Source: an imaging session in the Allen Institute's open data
# A slow see-saw among inhibitory neurons while a mouse waits for the picture to change

A thirsty mouse watches a motionless pattern of stripes and waits for it to turn. Sometimes nothing on the screen changes for half a minute, so one might expect its visual cortex to adapt and fall quiet. In this session most inhibitory neurons did the opposite. Four in five grew more active, covering about two-thirds of the gap between their resting and running levels. A small group, one cell in twenty, sank as the others rose. When the stripes finally turned and water arrived, much of the exchange was undone within a second and a half.

This looks like a signal of mounting expectation, but it depended on the picture. It was strong with horizontal stripes and weak with vertical ones, although both led to the same reward. The slow balance of inhibition here seems to reflect what is on the screen, and perhaps also the state of the animal.

## The circuit and the experiment

Other work divides cortical inhibitory neurons into a few families. Parvalbumin (PV) cells inhibit the bodies of excitatory neurons, and somatostatin (SST) cells inhibit their dendrites. VIP cells mainly inhibit SST cells, which inhibit them in return. Layer 1 holds further types. In visual cortex, SST cells favour strong stimuli and VIP cells weak ones (Millman et al., 2020, eLife).

Here all these families carried the calcium indicator jGCaMP8s, so no cell's family is known. Eight planes of primary visual cortex, 44 to 332 µm deep, were imaged 9.5 times a second for an hour in one six-month-old female mouse. The results describe 577 cell bodies with clear signals. Activity is given as ΔF/F, the fractional rise in fluorescence above baseline. The average of all cells was about 0.09 at rest and 0.52 during running, which sets the scale.

The mouse was at the first training stage of a change-detection task. A stationary grating stayed on the screen and now and then turned by 90 degrees. A lick within about a second earned water, and in this task early licks postpone the change. There were four gratings, two of each orientation. I call the 90° and 270° gratings horizontal and the 0° and 180° gratings vertical, following the usual convention.

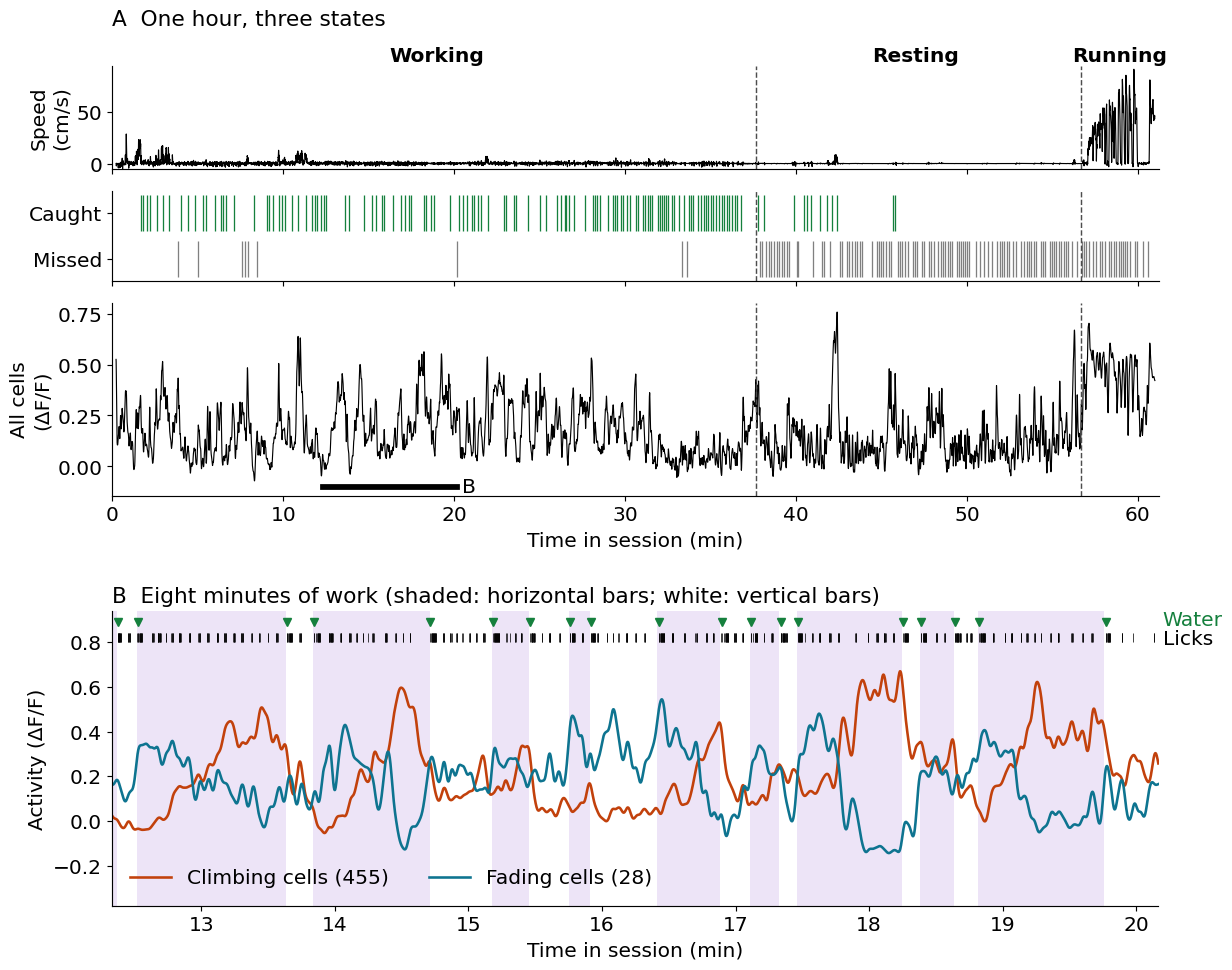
The hour fell into three parts (panel A). For 38 minutes the mouse worked while mostly staying in place. Leaving aside free rewards, it caught 121 of 130 changes, with a median reaction time of 0.46 s, where its spontaneous licking would have caught about 30%. It was also impatient, licking in short bouts roughly every four seconds, and so stretched some waits to a minute. It then rested for 19 minutes and caught 12 of 108 changes. In the last four minutes it mostly ran and caught none. Panel B shows a clear stretch of the see-saw during work.

## 1. Most inhibitory cells climb during a long wait

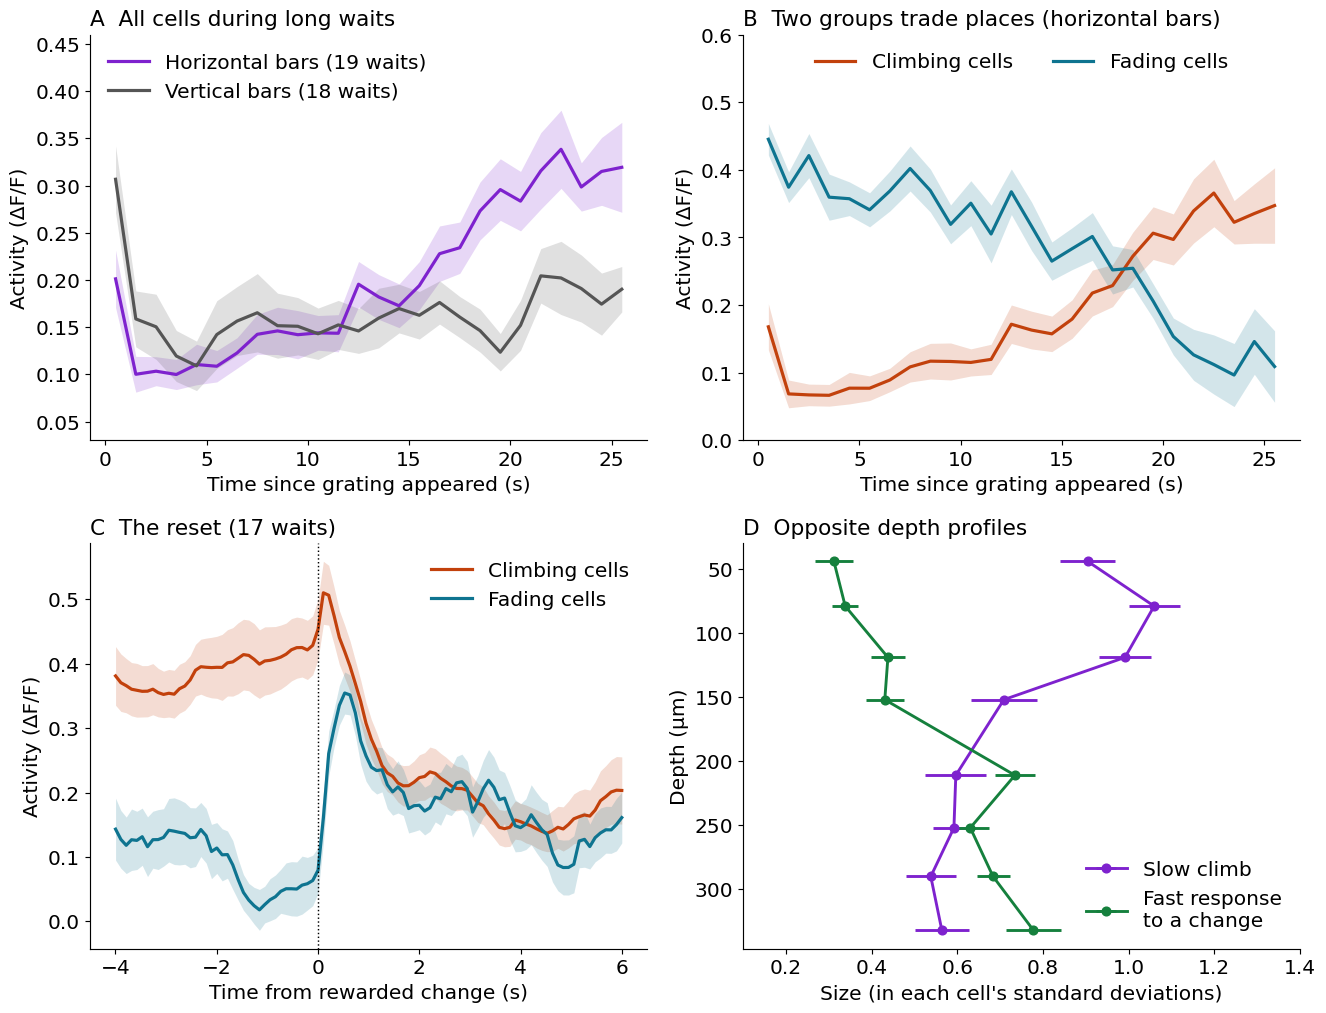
The working mouse sat through 19 waits longer than 20 s in front of horizontal bars. Mean activity was 0.12 at 4–8 s, 0.26 at 16–20 s, and 0.35 in the last four seconds before the change (panel A). It rose in 18 of the 19 waits, and by more than in any of some 5,000 time-shifted versions of the recording. Individually, 455 cells (79%) rose significantly, on average from 0.09 to 0.39. I call them climbing cells. The smooth average hides variety: in six waits the rise came as a step lasting four seconds or less.

Vertical bars had much less effect. Over 18 waits of similar length, the rise was 0.06 ± 0.05, against 0.23 ± 0.03 for horizontal bars (mean ± standard error; p = 0.009). This difference was unexpected, but it held in a separate set of 32 shorter waits, lasting 11–20 s. There activity rose by 0.09 with horizontal bars and fell by 0.03 with vertical bars (p = 0.002). Vertical bars may only delay the climb, since all four vertical waits of about 40 s or more ended higher than they began.

Locomotion and licking do not explain it. The climb was just as large (0.22) in the 14 waits without locomotion. The lick rate barely changed while activity doubled, going from 0.8 to 0.9 per second, and fell to 0.2 only in the pause that allowed the change. Neither licking nor wheel speed differed detectably between orientations. With the glow of surrounding tissue fully subtracted, 444 cells still climbed.

Whether the climb needs a working animal is unsettled. At rest, horizontal waits of 11–20 s brought a rise of only 0.02 ± 0.03, but there were just seven, and none lasted longer. During work, activity before a change was unrelated to reaction time (rank correlation −0.02).

A faster relative of this effect is known. During ten seconds of a drifting grating, VIP and PV cells grow more responsive, with time constants of six to eight seconds, while most SST cells weaken (Heintz et al., 2022, Nature Communications). The climb here took tens of seconds and involved too many cells to belong to one family. A shared rise in excitation, or release from a shared source of inhibition, is the likely cause.

## 2. Twenty-eight cells move the other way

Twenty-eight cells (5%) declined during the same waits, from 0.37 to 0.10 (panel B). I call them fading cells. The decline is not a product of picking them: cells chosen from the other waits fell in the left-out wait 18 times out of 19. With vertical bars they started lower and held steady, at 0.23 early and 0.21 late. They were strongly visual, answering a change twice as strongly as the climbing cells did.

The two groups were opposed only under some conditions. Their slow fluctuations correlated at −0.74 during work with horizontal bars and −0.30 with vertical bars. At rest they moved together, at +0.31.

Running reproduced half of the see-saw. It lifted the climbing cells to 0.53, from 0.15 in the stationary working mouse. The fading cells, at 0.29, stayed near their working level of 0.24, well above their 0.06 at rest. Across cells, the relative size of the climb matched the effect of the final run poorly (rank correlation 0.2) but that of brief walks during work moderately well (0.5, against 0.82 between two halves of the waits). The climb may therefore share an arousal signal with locomotion; the pupil was not available to check.

My guess is that the fading cells are SST cells, driven by a large grating and holding other interneurons down. As their drive wanes, VIP, PV and layer 1 cells would be released, and VIP cells would push the SST cells lower still. Two observations argue against a simple one-way version of this. Fluctuations in the climbing cells tended to come first, by a loosely defined one to two seconds. And at rest the fading cells still declined, by 0.10, with little climb in the others. Mutual inhibition could fit, as could one outside input pushing the groups in opposite directions.

## 3. A rewarded change resets the balance

Seventeen long horizontal waits ended in a reward (panel C). Within half a second the fading cells jumped from 0.06 to 0.34, then settled near 0.16 with the new vertical bars. The climbing cells gave a brief response and then dropped from 0.41 to 0.22 by 1.5 s, reaching 0.17 over the next few seconds. Mean activity fell in 16 of the 17 cases. Premature licks late in a wait brought no such drop.

Across all caught changes during work, 61% of cells were below their earlier level while the mouse drank, and 10% were above it. That might seem at odds with the finding that reward excites most VIP cells across the cortex (Szadai et al., 2022, eLife). But the drop appears to be mostly the loss of what had built up. Between minutes 32 and 37 the mouse caught 29 of 31 changes, with a median wait of only 8 s. Activity between changes stayed at 0.04, lower even than at rest, and now 111 cells rose after reward while 21 fell.

One possible trigger for the reset is fresh visual drive to the fading cells, though the size of their jump did not predict the size of the drop. Water and the new picture almost always came together, so their roles cannot be separated.

## 4. The slow signal is shallow and the fast signal is deep

A change excited 510 cells (88%) and suppressed 20. The response began within a tenth of a second and peaked at about a quarter of a second. It ran opposite to the climb in depth (panel D, which uses changes missed at rest).

In the upper three planes, 44–119 µm, 94% of cells climbed. Their median climb was 0.25 and their median response to a change only 0.07. In the lower three planes, 252–332 µm, 68% climbed, with a median climb of 0.15 and a change response of 0.20. During work the change responses were smaller, 0.02 above and 0.13 below. Both gradients remained when each cell was scaled by its own variability and the surrounding glow was fully subtracted. Of the 28 fading cells, 24 lay at 152 µm or deeper.

This fits known anatomy. Layer 1 and upper layer 2/3 are rich in VIP and neurogliaform cells, which receive feedback and neuromodulatory input. PV and SST cells become more common below, nearer the main input from the thalamus. The gradient probably reflects this changing mixture.

## 5. Inhibitory cells distinguish gratings of the same orientation

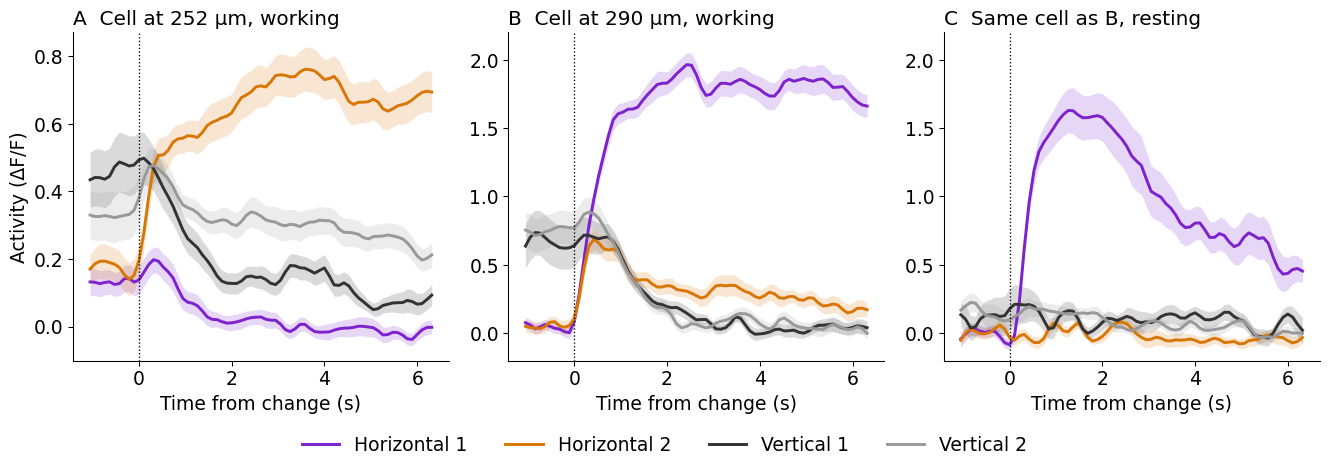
Inhibitory neurons are often described as broadly tuned, yet 60% of these cells distinguished among the four gratings 3–6 s after a change. The population identified orientation on more than 99% of held-out presentations. More surprisingly, it told the two horizontal gratings apart on all 137 presentations. These differ by a half turn, which leaves orientation unchanged and presumably shifts the light and dark bars.

One cell at 252 µm held 0.70 for one horizontal grating and −0.01 for the other (panel A). The most extreme cell, at 290 µm, had the reverse preference, with 1.80 against 0.25, and was nearly silent for vertical bars (panel B). In all, 222 cells separated the pair, including 52% of deep cells and 22% of shallow ones, typically by about 0.12. Such cells probably draw on inputs that cover the same small patch of light or dark.

The two vertical gratings were harder to tell apart. Accuracy was 81% overall, 84% within the working period and 93% within the resting period. At the end of waits longer than 20 s, the population identified the horizontal grating in 19 of 19 cases, but the vertical grating in only 11 of 21. It was already near chance early in those waits (12 of 21).

One guess would explain both this asymmetry and the climb. Head-fixed mice move their eyes almost entirely sideways: 97% of saccades lie within 45 degrees of horizontal (King et al., 2023, eNeuro). A sideways movement shifts vertical bars across the retina but slides along horizontal bars. Vertical bars would be repeatedly refreshed, which would blur their position and keep the fading cells going. Horizontal bars would stay put, which would preserve their position and let adaptation tip the see-saw.

In support, lick bouts excited the fading cells more with vertical bars than with horizontal ones (0.17 against 0.13; p = 0.006). Against it, the population as a whole showed no such difference. Nor did the horizontal image simply fade from the cortex, because the two horizontal gratings were as well separated at the end of a wait as at its start. Eye tracking would be needed to test the idea.

## 6. Changes evoke more inhibitory activity at rest than during work

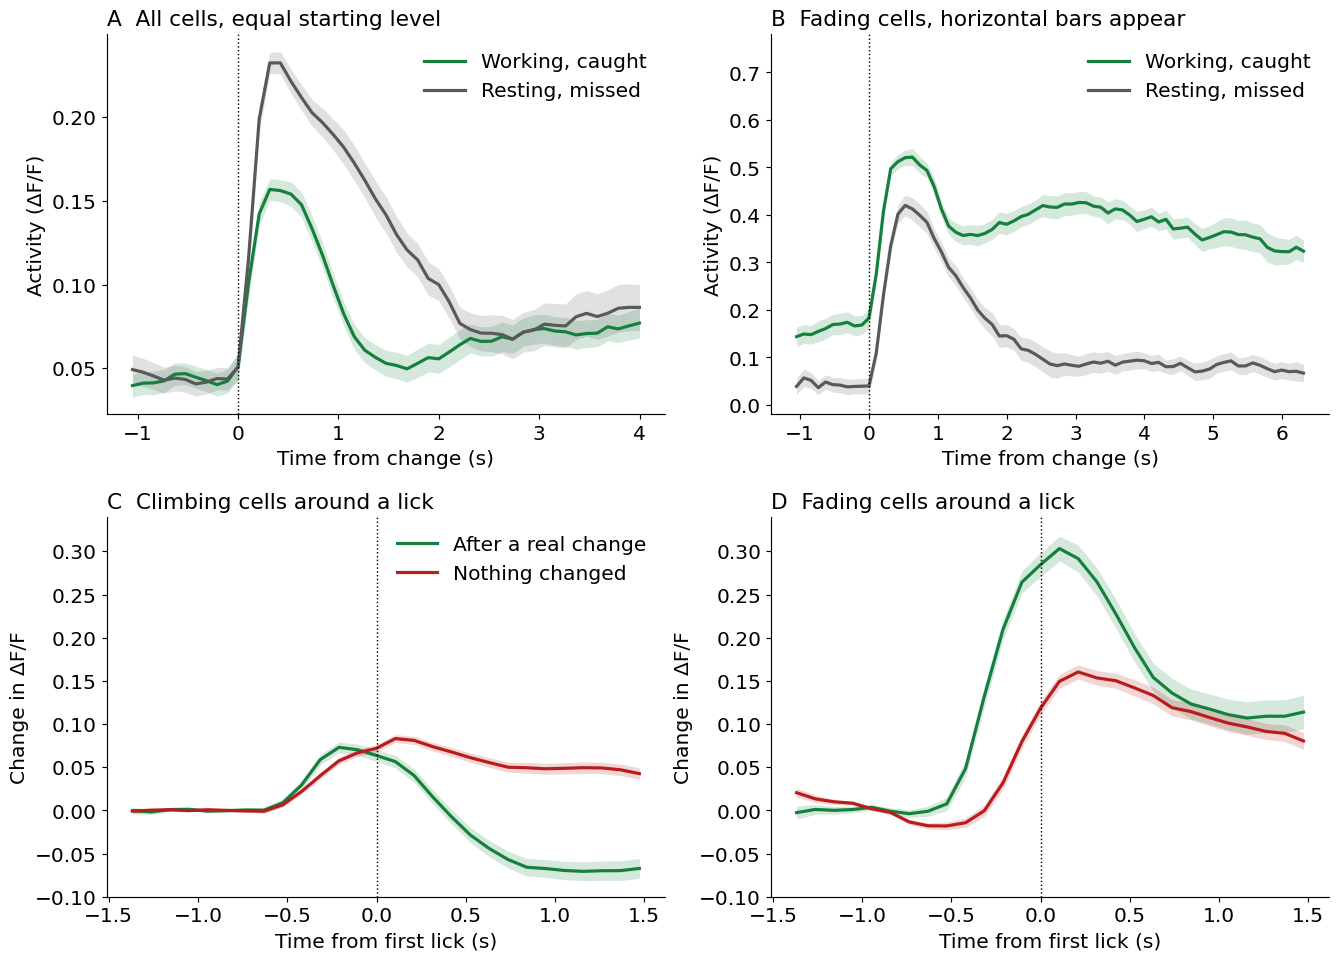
When the mouse stopped working, its interneurons did not stop responding. In the first third of a second, the population rose by 0.16 for changes missed at rest and by 0.10 for changes caught during work. With starting levels matched, the responses were still 0.17 and 0.11 (panel A). Much the same cells took part in both states (correlation 0.79).

The difference followed the period rather than the choice, since the 12 changes caught during the resting period also evoked 0.16. Rest came later, so satiety may contribute. The mouse was not blind to changes once it had given up. In the final run it slowed at 15 of 16 changes, on average from 43 to 13 cm/s, without licking in time for any.

What rest removed was persistence in certain cells. Three to six seconds after horizontal bars appeared, the fading cells held 0.37 during work and 0.33 during running, but only 0.08 at rest (panel B). Its return during running argues against bleaching, and suggests a need for alertness or movement more than for the task. The selective cell at 290 µm behaved similarly, starting almost as strongly at rest but sagging to 0.71 instead of 1.80 (previous figure, panel C). Other cells kept their signal, including the one at 252 µm.

A plausible mechanism is that the alert cortex maintains SST-like inhibition, which trims the next burst in other cells. At rest that inhibition would lapse, and each change would set off a larger, longer burst.

## 7. The population surges before a lick even when nothing has changed

The working mouse made 256 well-isolated bouts of premature licking. Activity began to rise about 0.4 s before the first lick, close to its reaction time to real changes, and 514 cells (89%) took part. The surge was as large when the wheel was stillest. The brain starts to shift about 0.3 s before a lick, but this is an unlikely source, because nearly all the affected cells brightened.

Just before the lick, the climbing cells rose about equally for false and real changes, by 0.06 and 0.07 (panel C). The fading cells had risen by only 0.06 before a premature lick, against 0.24 after a real change (panel D). They were late rather than absent: 0.2 s after the lick they peaked at 0.16, twice the climbing cells' peak and half their own for a real change. The population pattern separated the two cases with 96% accuracy on held-out licks.

The resting cortex also surged by itself, about once every five seconds, with no change, lick or wheel movement. These surges partly resembled the visual response (correlation across cells 0.56). The fading cells again joined late and peaked at 0.12, against 0.33 for a real change, whereas the climbing cells reached 0.14 against 0.16.

Both groups thus respond to internal as well as visual events, probably through broad arousal or movement-related input. A real change brings an earlier and two to three times larger response in the fading cells.

## 8. Removing the grating boosts some cells and suppresses others

About 20 s without a grating came at each end of the session, so these are single observations. When the first grating appeared, 26 of the 28 fading cells rose, and their mean went from −0.12 to 0.28. When the last grating ended, the mouse bolted, reaching 84 cm/s. Compared with earlier running at the same average speed, the fading cells dropped from 0.31 to 0.11, or from 0.22 to 0.12 leaving out their burst at the start of each run.

The climbing cells as a group did not change, but some individual cells changed greatly. Twenty-four, mostly already active during running, gained more than 0.5. Sixteen of these lay at 152 µm or shallower, a modest excess, since 46% of all cells did. Seventeen lost more than 0.5, and 16 of these lay at 211 µm or deeper. Equally long stretches of running with a grating produced at most nine such shifts.

The most extreme cell, at 79 µm, averaged 0.00 at rest, 0.30 when running with a grating, and 1.96 when running without one. That is the profile expected of a VIP cell, excited by locomotion and suppressed by strong contrast (Millman et al., 2020).

## What this suggests

In trained mice viewing familiar flashed images, VIP cells ramp up between flashes and are suppressed when the image arrives (Garrett et al., 2020, eLife). This mouse, still at the first training stage, showed a similar shape stretched over tens of seconds and spread across most of its inhibitory cells. Its dependence on orientation cautions against reading every ramp before a reward as anticipation. An unchanging image, an alert animal and two mutually inhibiting sets of cells may be enough. Whether the excitatory neurons end up more or less inhibited is unknown, because they were not recorded and many interneurons inhibit one another.

